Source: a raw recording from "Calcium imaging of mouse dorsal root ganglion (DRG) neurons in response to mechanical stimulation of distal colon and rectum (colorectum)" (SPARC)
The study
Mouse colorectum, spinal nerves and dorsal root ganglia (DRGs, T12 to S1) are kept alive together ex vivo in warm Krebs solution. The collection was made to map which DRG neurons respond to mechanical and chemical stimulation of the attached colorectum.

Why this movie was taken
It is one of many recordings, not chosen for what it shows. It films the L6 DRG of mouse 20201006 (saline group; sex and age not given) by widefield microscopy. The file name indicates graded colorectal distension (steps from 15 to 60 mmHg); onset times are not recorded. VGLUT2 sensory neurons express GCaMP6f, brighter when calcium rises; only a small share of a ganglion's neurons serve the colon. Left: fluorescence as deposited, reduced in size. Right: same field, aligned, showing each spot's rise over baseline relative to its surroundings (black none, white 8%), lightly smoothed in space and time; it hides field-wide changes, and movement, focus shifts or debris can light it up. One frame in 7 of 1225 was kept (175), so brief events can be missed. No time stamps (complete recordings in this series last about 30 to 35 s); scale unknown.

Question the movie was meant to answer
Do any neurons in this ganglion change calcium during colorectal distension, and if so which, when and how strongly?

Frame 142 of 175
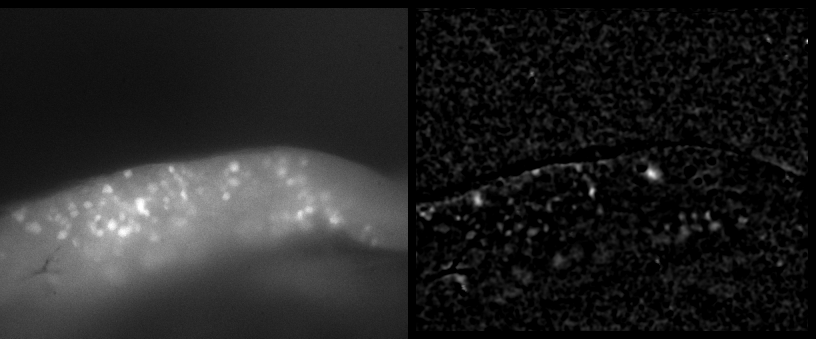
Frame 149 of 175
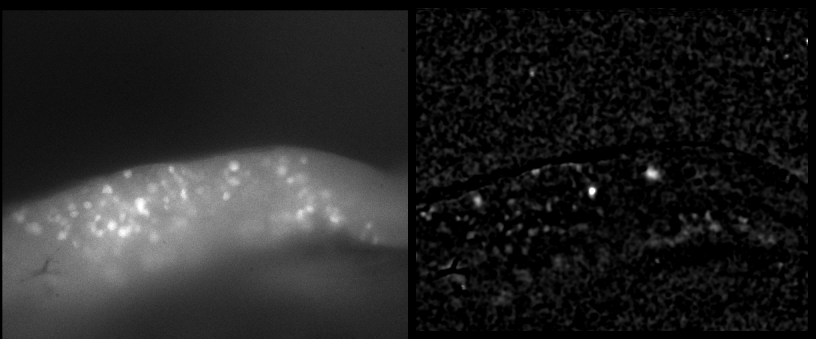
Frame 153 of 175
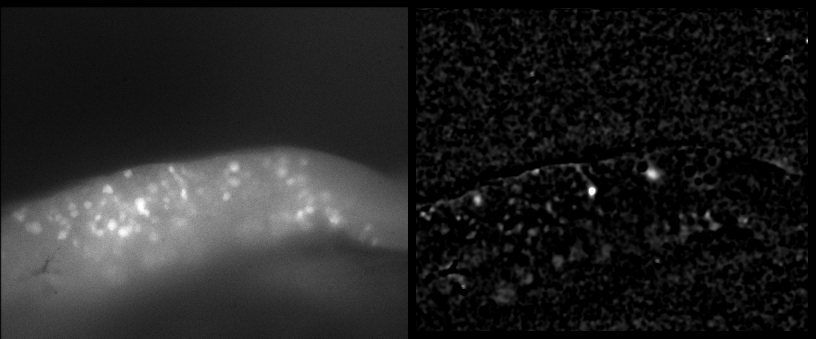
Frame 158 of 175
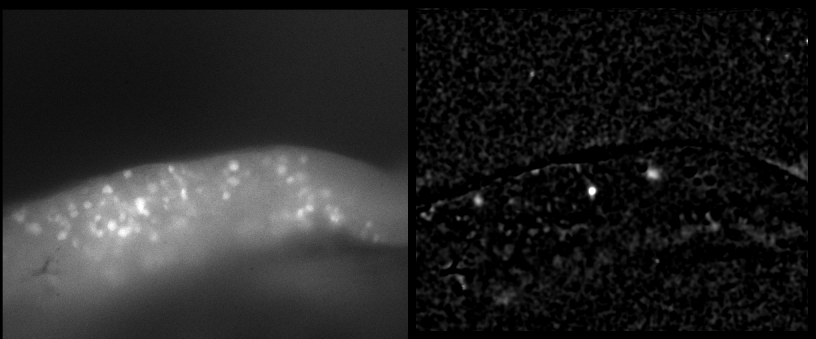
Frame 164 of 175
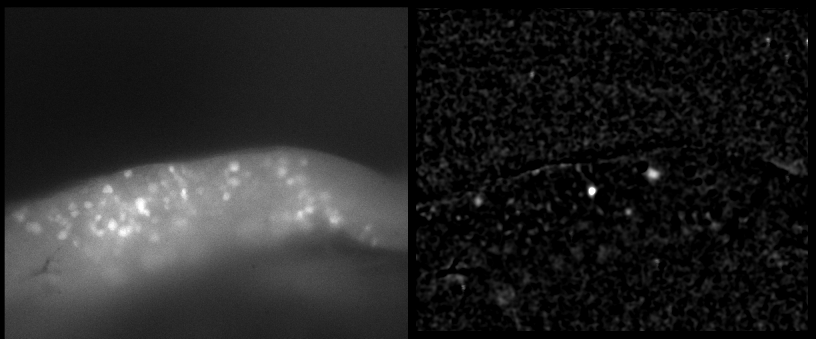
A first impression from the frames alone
A neuron starts after the largest pull eases and stays at the map's ceiling to the end. Frames: the soma is silent during all four displacements. It emerges more than a second after the fourth eases, climbs to the ceiling by frame 149 and never visibly falls, while the capsule and streak signals beside it wax and wane. Known: GCaMP6f in DRG somata usually recovers within one to two seconds, so several seconds at the ceiling means continued calcium entry or impaired clearance. Inference: a release-activated afferent, an ending excited by gut contraction after distension, afterdischarge, spontaneous firing, or a soma losing calcium control. A cell silent to rising stretch but active after release would be missed by analyses scored only during the steps.

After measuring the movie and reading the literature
A neuron brightens late and stays bright
In a mouse sensory ganglion still attached to the gut, one nerve cell that showed no response to four gut stretches began a slow, lasting calcium rise about 1.5 seconds after the last stretch ended; the rise is real, but it followed only 1 of 12 stretch releases across three recordings, so its link to release is not shown.

First, what cannot be settled: no recording without distension was tested, stimulus times and recording order are missing, and the release test came out against the claim. At the matched position the cell rises after 1 of 12 releases: 1 of 4 here, 0 of 8 in the siblings.

The observation itself holds. A small soma at the edge of the dense group stays within about 2% of baseline through four displacements, brightens from about frame 136 and plateaus 20% above its surround to the end. The right-hand map clips; the left panel does not and shows the same plateau. If the displacements are the published 5-s steps, the rise starts about 1.4 s after release, takes about 3 s and holds nearly 5 s. Sharpness is flat during the climb, and among 93 bodies the target stands at +0.19 against a spread of 0.007. The difference image is one round spot. Map processing did not create it; keeping one frame in seven hides whether it is built from spikes.

In Lyr2 the matched spot does not rise in about 9 s after the last release. In Lyr3 it is about 13% up before the first displacement and sinks through the later steps, still by 9% between rest periods of similar sharpness. That partly meets the first reader's own refutation: elevation at an unrelated time.

Evidence against my reading is real. A second soma shares the pattern, high late in Lyr1 and at the start of Lyr3, as a common cause or a tail from a preceding run would give. In Lyr2 a different soma rises about 13% from about frame 146, again only after the last release. Both onsets fall near a second, smaller settling of the tissue, and muscular afferents respond to contraction. Without pressure or gut-wall records, two coincidences are a lead; Lyr3 settles similarly without recruiting a comparable cell. The scan for onsets at other times was swamped by focus steps, so there is no base rate.

Slow recovery is notable: the nearest paper, from the same laboratory, reports return to baseline in 1-2 s (PMC6513768). The passages read describe step- and shear-based classes and no late riser; spontaneous DRG calcium activity is in print. I judge sporadic or ongoing activity likeliest (about 50%), a post-distension gut cause next (about 32%). Seen: one late, sustained calcium rise. Untested: its cause, its tie to release, and whether the cell serves the colon.

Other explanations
(a) Afferent excited by late gut contraction, relaxation or fluid outflow after distension, about 32%. For: a secondary settling of the tissue (10 to 8 px at about frames 130-137 in Lyr1; 6 to 4 px at about 146-150 in Lyr2) coincides with the target's onset in Lyr1 and another soma's in Lyr2; Lyr1 tissue jitters from frame 147 (1.41 px per frame against 0.12-0.25 earlier); muscular afferents respond to contraction (PMC6288476); a second soma shares the target's Lyr1/Lyr3 pattern. Against: similar settling in Lyr3 recruits no comparable soma; the jitter starts after the rise; no gut video or pressure trace.
(b) True release (off) afferent or stretch-evoked afterdischarge, about 8%. For: timing of one event. Against: 1 of 12 releases, and no stretch response to outlast.
(c) A soma losing calcium control, about 5%. For: smooth, sustained. Against: flat plateau; the matched soma falls to baseline in Lyr3 (if recorded later; order unknown).
(d) Focus, motion, spill or processing artefact, about 3%. Against: one round spot at +20% in the unprocessed panel while sharpness is flat. For: focus moves many bodies by 4-13% at the last release and steps the Lyr3 trace, so small changes here cannot be trusted.

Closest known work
Nearest: PMC6513768 (opened, passages): same group, similar ex vivo preparation, GCaMP6f in L5-S1 DRG with graded distension. Same: soma transients and classes. Differs: recovery in 1-2 s; a term search for afterdischarge, spontaneous, sustained, prolonged, delayed found no match. Left as new: one soma with a seconds-long rise starting after the last step.
PMC7991386 (opened, passages): method paper; single-spike duration about 1.3 s and step-based classes; no late riser in passages read.
PMC11017743 (opened, passages): spontaneous DRG calcium activity with GCaMP6s. Same: activity without an applied stimulus. Differs: CFA inflammation, L4, in vivo, slower indicator.
PMC6288476 (opened, passages): review; muscular colorectal afferents respond to contraction. Same: basis of rival (a). Differs: no late soma rises imaged.
PMC3791392 (opened, passages): stretch-activated calcium in rectal afferent endings under nifedipine. Differs: activity during stretch.
PMC5106201 (opened, passages): in vivo DRG GCaMP; no spontaneous activity after saline injection.
PMC13254814 (opened, passages): bladder afferents with filling and emptying; cites spontaneous contractions exciting afferents.

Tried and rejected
Ceiling entirely a display effect: rejected, the left panel also plateaus. Focus or motion: rejected for the 20% rise. The large distension-locked soma in Lyr2/Lyr3 as the same cell: rejected, it lies about 11 px away and serves as a positive control. Small distension-locked modulation at the target in Lyr2 (about 2%): treated as focus or spill. Exponential fit to the Lyr3 decline: degenerate, no time constant quoted. Automated scan for sustained onsets at any time: swamped by focus steps at frames 120-130 in all three recordings, so it gives no base rate; it does recover the target (frame 138) and the Lyr2 soma (frame 147). S1 movie: registration poor, nan trace, not used; L1 movie: slow ramp from about frame 50 at (320,232), not a release onset. Recording order of the layers: not established.

